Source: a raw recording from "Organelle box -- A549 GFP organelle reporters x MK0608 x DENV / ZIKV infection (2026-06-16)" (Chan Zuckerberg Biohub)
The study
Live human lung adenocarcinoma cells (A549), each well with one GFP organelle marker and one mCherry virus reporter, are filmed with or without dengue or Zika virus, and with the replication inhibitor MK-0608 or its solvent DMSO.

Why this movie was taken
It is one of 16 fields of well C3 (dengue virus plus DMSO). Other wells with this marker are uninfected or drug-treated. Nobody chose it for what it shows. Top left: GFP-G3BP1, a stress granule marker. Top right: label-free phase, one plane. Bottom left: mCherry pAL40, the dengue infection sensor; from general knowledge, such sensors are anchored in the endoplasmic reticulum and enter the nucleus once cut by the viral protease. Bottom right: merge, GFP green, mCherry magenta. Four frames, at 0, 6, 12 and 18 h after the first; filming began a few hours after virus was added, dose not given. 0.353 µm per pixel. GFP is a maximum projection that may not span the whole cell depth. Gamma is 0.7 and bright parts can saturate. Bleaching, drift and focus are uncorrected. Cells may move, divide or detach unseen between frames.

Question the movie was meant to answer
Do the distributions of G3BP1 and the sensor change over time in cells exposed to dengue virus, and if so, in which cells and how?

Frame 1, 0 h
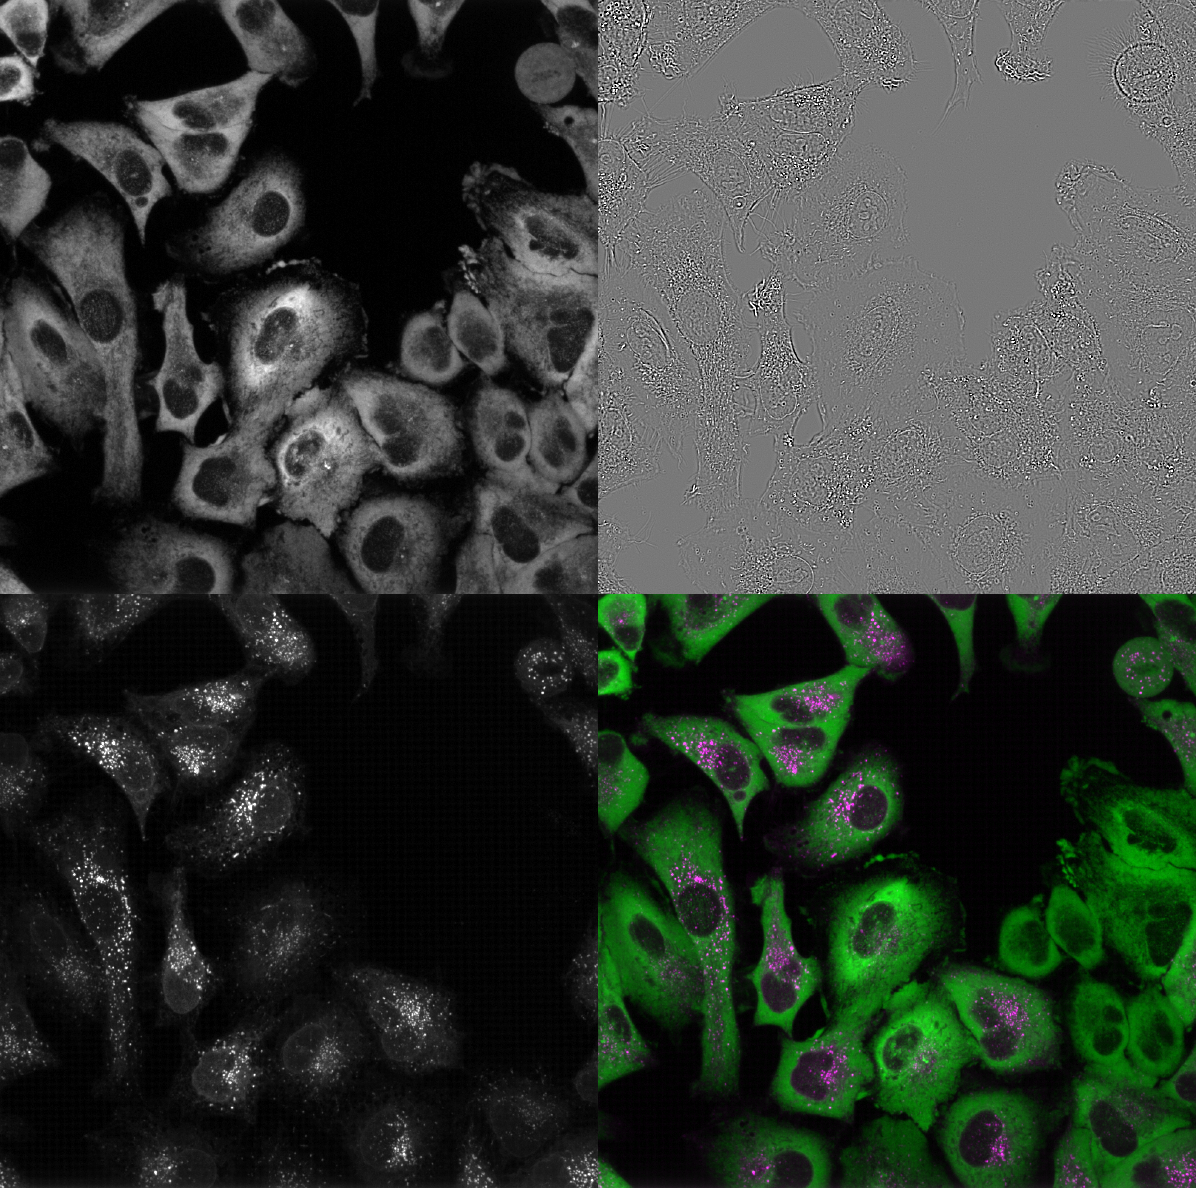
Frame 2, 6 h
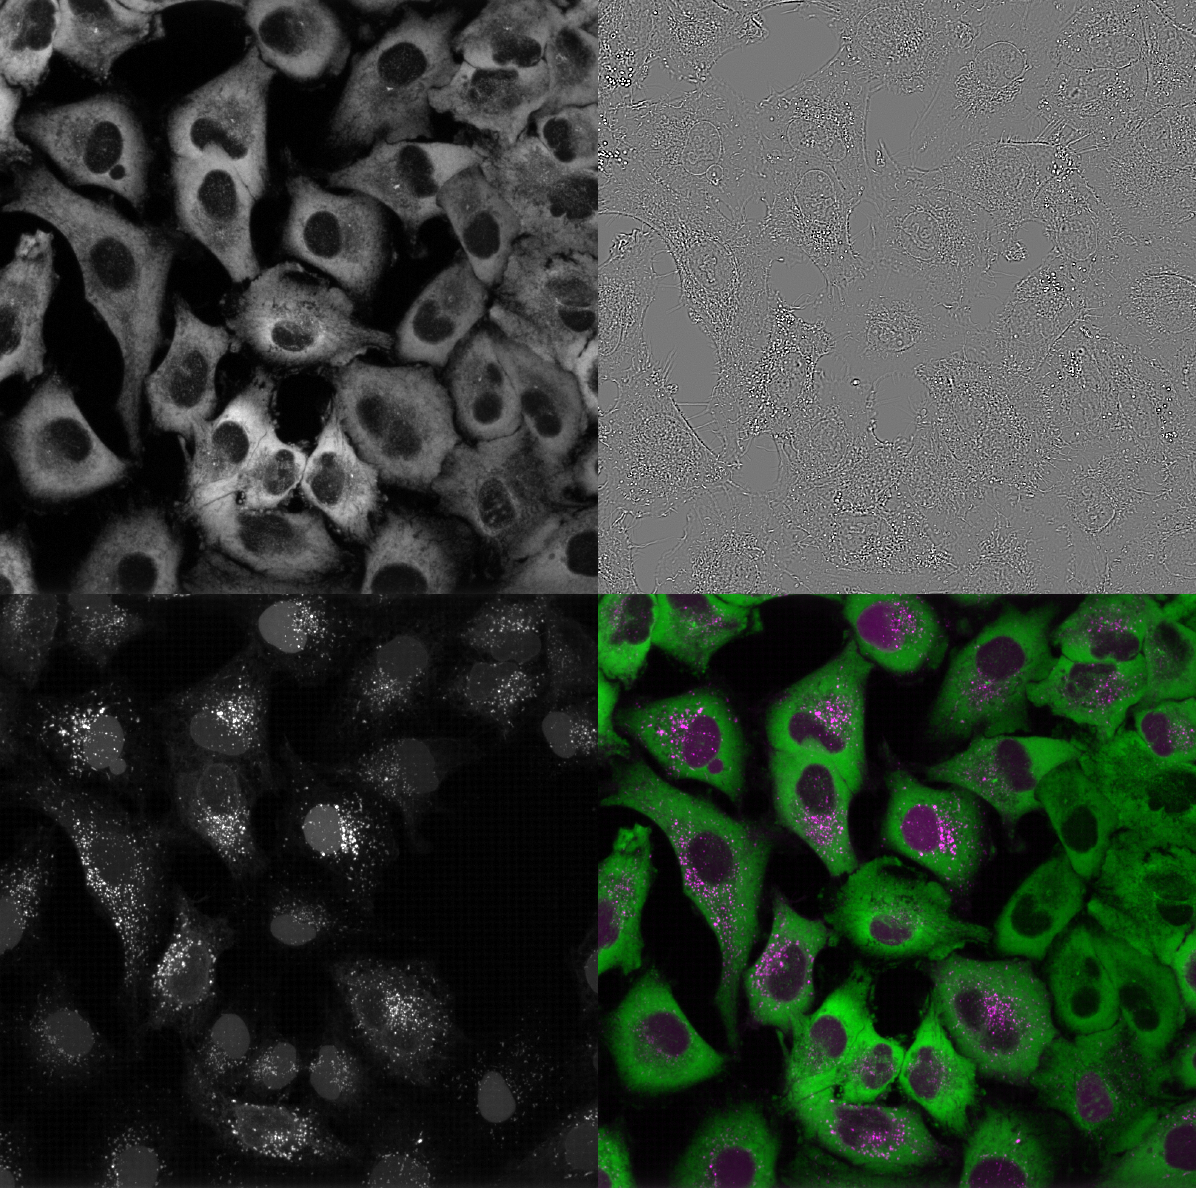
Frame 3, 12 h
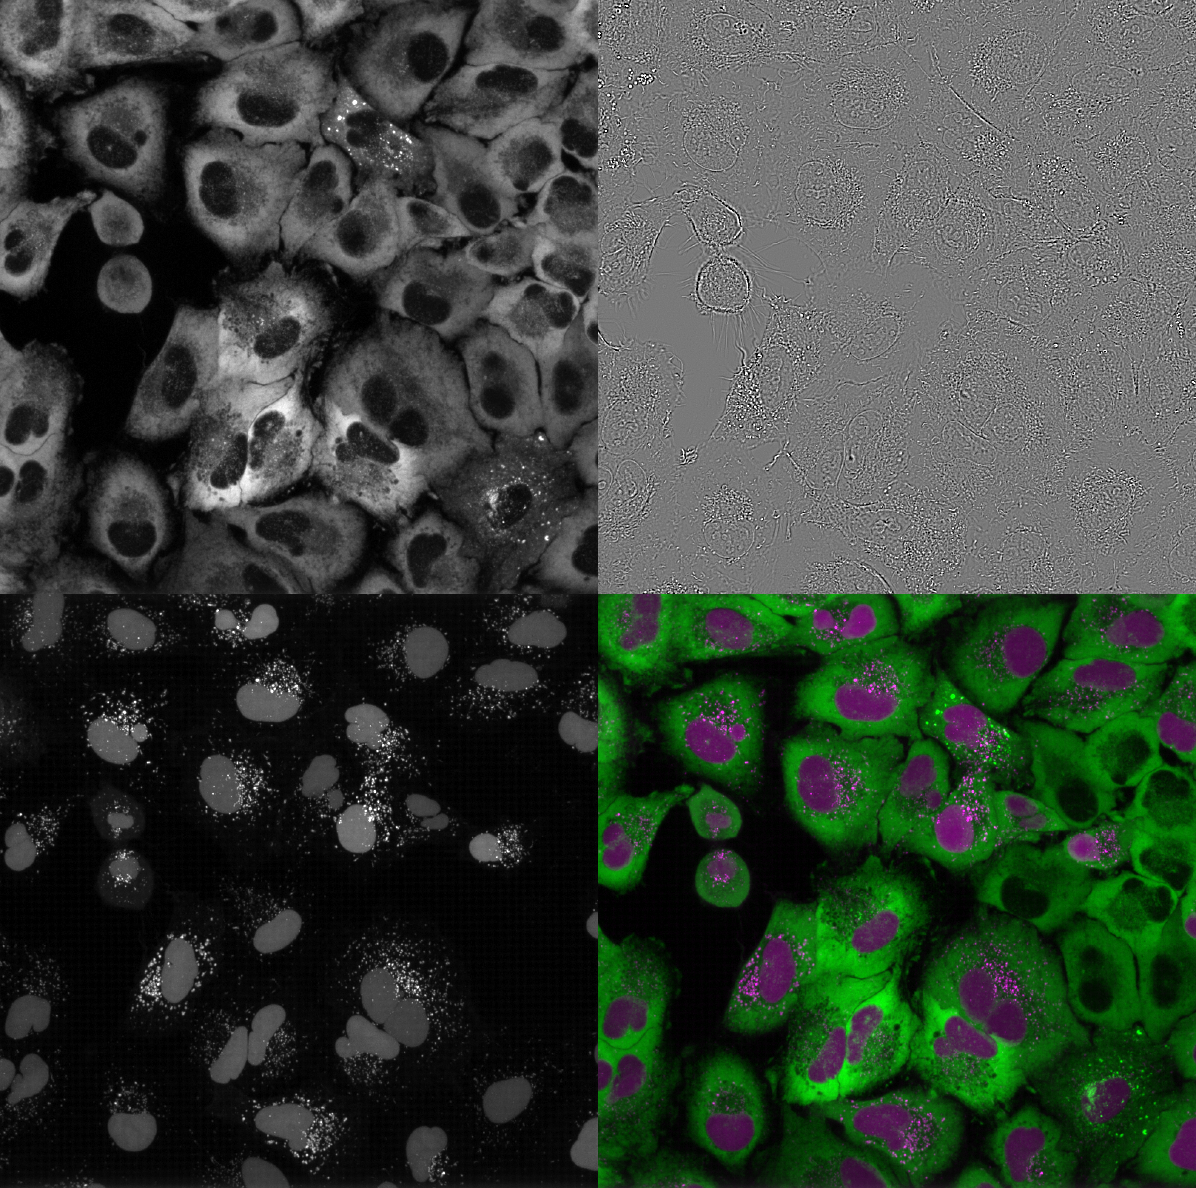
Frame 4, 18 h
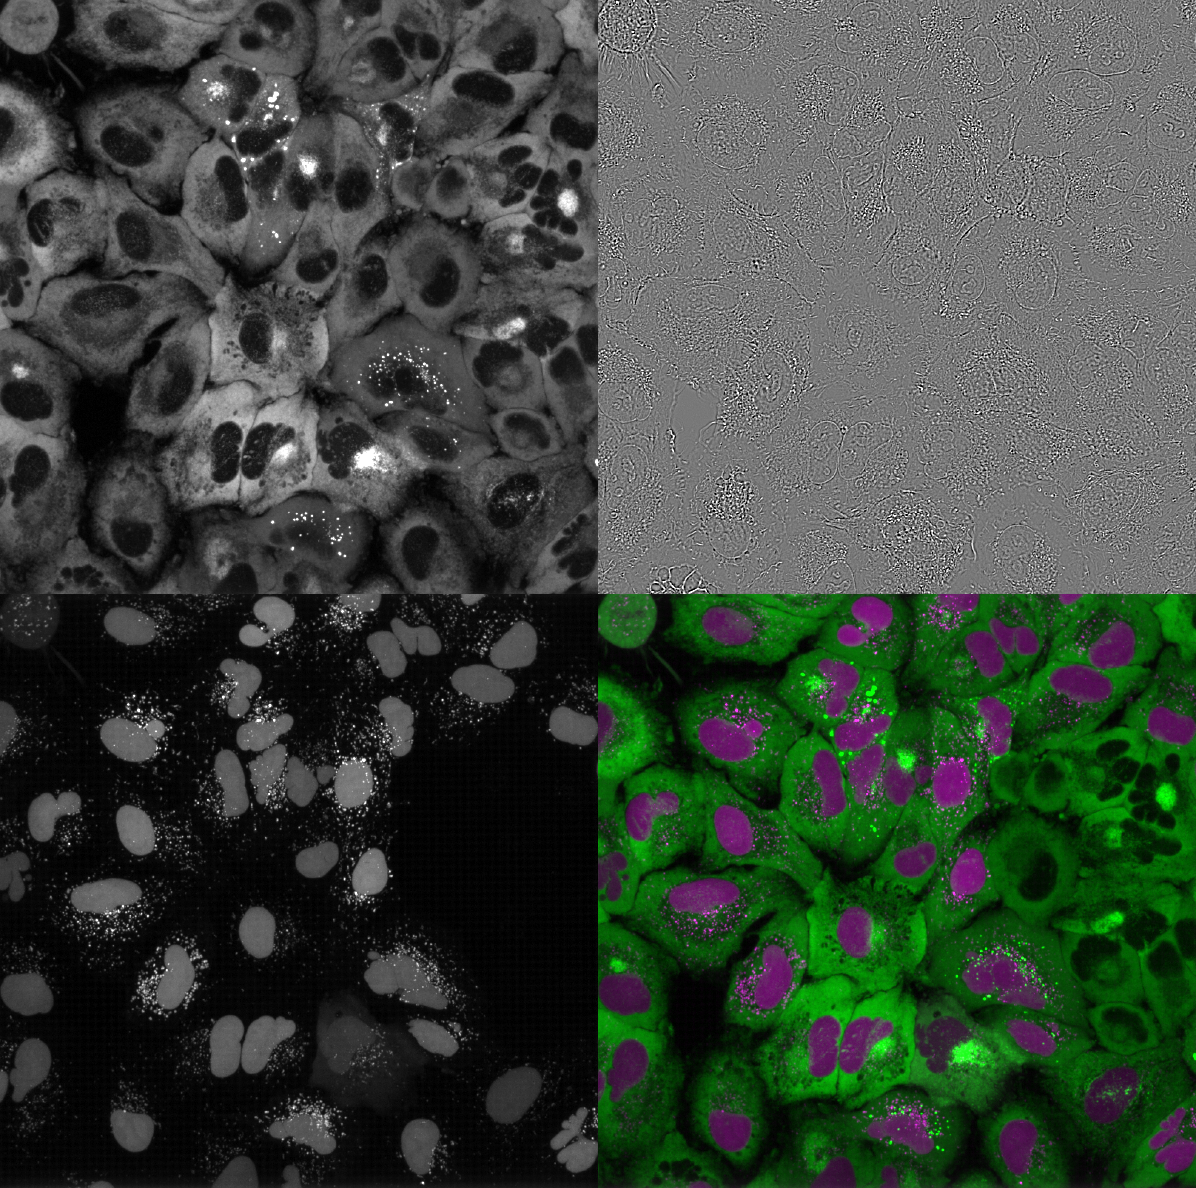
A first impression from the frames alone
G3BP1 gathers into one fuzzy clump in the hollow of the nucleus, a form distinct from scattered granules. At 18 h several cells hold a single large, soft-edged G3BP1 mass against an indented nucleus, while others hold many small discrete granules; at least one upper cell has both. Classical stress granules are usually multiple and dispersed. In the lower cluster the clump lies in or next to a perinuclear zone where G3BP1 was thin and mottled at 12 h, so the zone may be remodelled ER that later recruits G3BP1. Recruitment to replication membranes, an aggresome at the microtubule-organising centre, or merged granules are all inferences. My notes found no comparable clumps in three uninfected fields.

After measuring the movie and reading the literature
Stress-granule protein masses beside the nucleus in dengue-exposed cells
In one dengue-exposed field, nine of very roughly 50-60 cells had gathered the stress-granule protein G3BP1 into one soft mass 4-9 micrometres wide beside the nucleus after 18 hours of filming; the two uninfected fields and one drug-treated dengue field showed only small dots there, up to 2.4 micrometres among those measured.

No marker of virus, membrane, centrosome or stress granules is present in these cells, and there is no z-stack or frame between 12 and 18 h; cause and mechanism are therefore untested.

What is seen is clear. At 18 h, nine of very roughly 50-60 cells in the main field carry a single soft-edged G3BP1 mass beside or in the nuclear indentation, 4.2-8.6 µm across and 3.4-8.5 times brighter than nearby cytoplasm. Four are essentially unsaturated, and mCherry inside them does not rise with GFP. In the lower cluster and right margin no mass was there at 0, 6 or 12 h; the zone was thin and mottled. The first reader's description holds, mainly for the last frame. The maximum projection could merge granules at different depths, so the single-body form is less secure than the local excess of G3BP1.

Both sister fields of the same dengue well have bright masses, but only about two and one. Two uninfected fields and one dengue field with MK-0608 show none by eye, apart from an unresolved edge patch in the latter. With one well per condition this is an association. My shuffled montage placed every called clump in the dengue+DMSO well at 18 h, but I had already seen the frames, the detector missed the C3_1 masses, and it gave four hits in an uninfected field, judged to be bright corners. Sizes nearly meet: the smallest sister-field masses are 2.7-3.1 µm and the largest measured uninfected dot 2.4 µm. Pale discs and rings are no stronger than control dots. I therefore rest the claim on the nine bright masses.

My preferred reading, at about 0.4, is recruitment of G3BP1 to a juxtanuclear replication zone. The nearest paper opened, on Zika in Huh7 cells, shows G3BP1 with dsRNA and replication complexes (PMC6613768), and an arterivirus moves G3BP1 beside the nucleus without stress granules (PMC12282152). Against it, three of nine mass cells have no sensor, most sensor-positive cells have no mass, and one mass is visibly made of puncta. Gathered stress granules or RNase L bodies, the latter known in dengue infection (PMC11234502), or an aggresome in a failing cell remain possible; the largest mass lies in a cell with dim nuclear and hazy cytoplasmic sensor.

Left as new is the form, virus, cell type and timing, not G3BP1 relocation by a flavivirus. The record reports no result. Staining for dsRNA, NS3, gamma-tubulin and eIF3 at 18 h, z-stacks, and filming from 12 to 18 h would decide.

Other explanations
1. Stress granules or RNase L bodies gathered at the microtubule centre (about 0.25). For: granule cells and mass cells share fields and hours; the mass at (216,89) is made of puncta and its cell also has granules; C3_11 (134,492) has a compact centre with satellite granules. Against: smooth masses, and mass cells without granules. Untested: no frames between 12 and 18 h.
2. Aggresome-like deposit of the GFP fusion, or a dying cell (about 0.2). For: position in the nuclear hollow; the largest mass is in a cell with dim nuclear sensor (0.047) and sensor haze in the cytoplasm. Against: nuclear sensor is ordinary in others (0.226 at (248,449), a merged or neighbouring nuclear object of the lower cluster); lobed nuclei without masses are common in uninfected wells. Untested: no viability or p62/vimentin marker.
3. Well or field effect not caused by virus (about 0.1): one well per condition, strong field-to-field difference.
4. Projection, saturation, bleed-through or focus (about 0.05): the maximum projection could superimpose granules from different depths into one mass or show a thick region as brighter, and its depth range is unknown. It is unlikely to give 3.4-8.5x brightness in spread cells while equally dense uninfected fields, projected in the same way, show none; but without z-stacks the internal texture and single-body form cannot be trusted.

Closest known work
NEAREST, opened: PMC6613768, Zika in Huh7, fixed 1 day after infection: G3BP1, diffuse in mock cells, strongly colocalises with dsRNA and is isolated with replication complexes. Same: G3BP1 relocated by a flavivirus. Left as new: dengue, A549, live cells, and a single soft mass in the nuclear hollow appearing between 12 and 18 h of filming; its figure 5A was not viewable and may show a similar form.
Others opened: PMC8857493, JEV with VCP inhibitors, G3BP puncta overlap dsRNA next to NS3 in convoluted membranes; granules also in DENV. PMC12282152, arterivirus SHFV, G3BP1 goes to the perinuclear dsRNA region, asymmetric by 12 h, without true stress granules: close in form, different virus. PMC4081823, DENV-2 in Huh7, at most slight stress-granule induction. PMC5225315, DENV/ZIKV suppress stress granules. PMC10766649, Zika gathers ER, actin, tubulin and vimentin near the nucleus. PMC11234502, review: RNase L bodies in dengue, Zika and West Nile take up sfRNA; full-length flavivirus RNAs avoid stress granules. These were read by passage, not in full.
Abstract only: PMC10653888, PMC12968617, PMC7008361, PMC9640912.

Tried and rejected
Two threshold detectors flagged bright cells and corners and did not separate conditions. The all-sides contrast detector found the main field's masses but gave 4 hits in uninfected A3_5 at 18 h and missed C3_1's masses; its counts are not used as evidence of frequency. Whole-field brightness of wide objects does not discriminate: at 18 h uninfected A3_2 (0.80 at the 99.9th percentile) is as high as C3_14 (0.77). Low nuclear sensor in mass cells: inconsistent. Loss of the normal dot in infected cells: isolated dots per area at 18 h were 2.3, 1.3, 5.2 in C3, 5.0, 5.9 in A3, 10.9 in D3; C3_11 overlaps the controls, so not established. A sixth movie and a last dengue-specific search were refused, so absence from print is not fully tested.

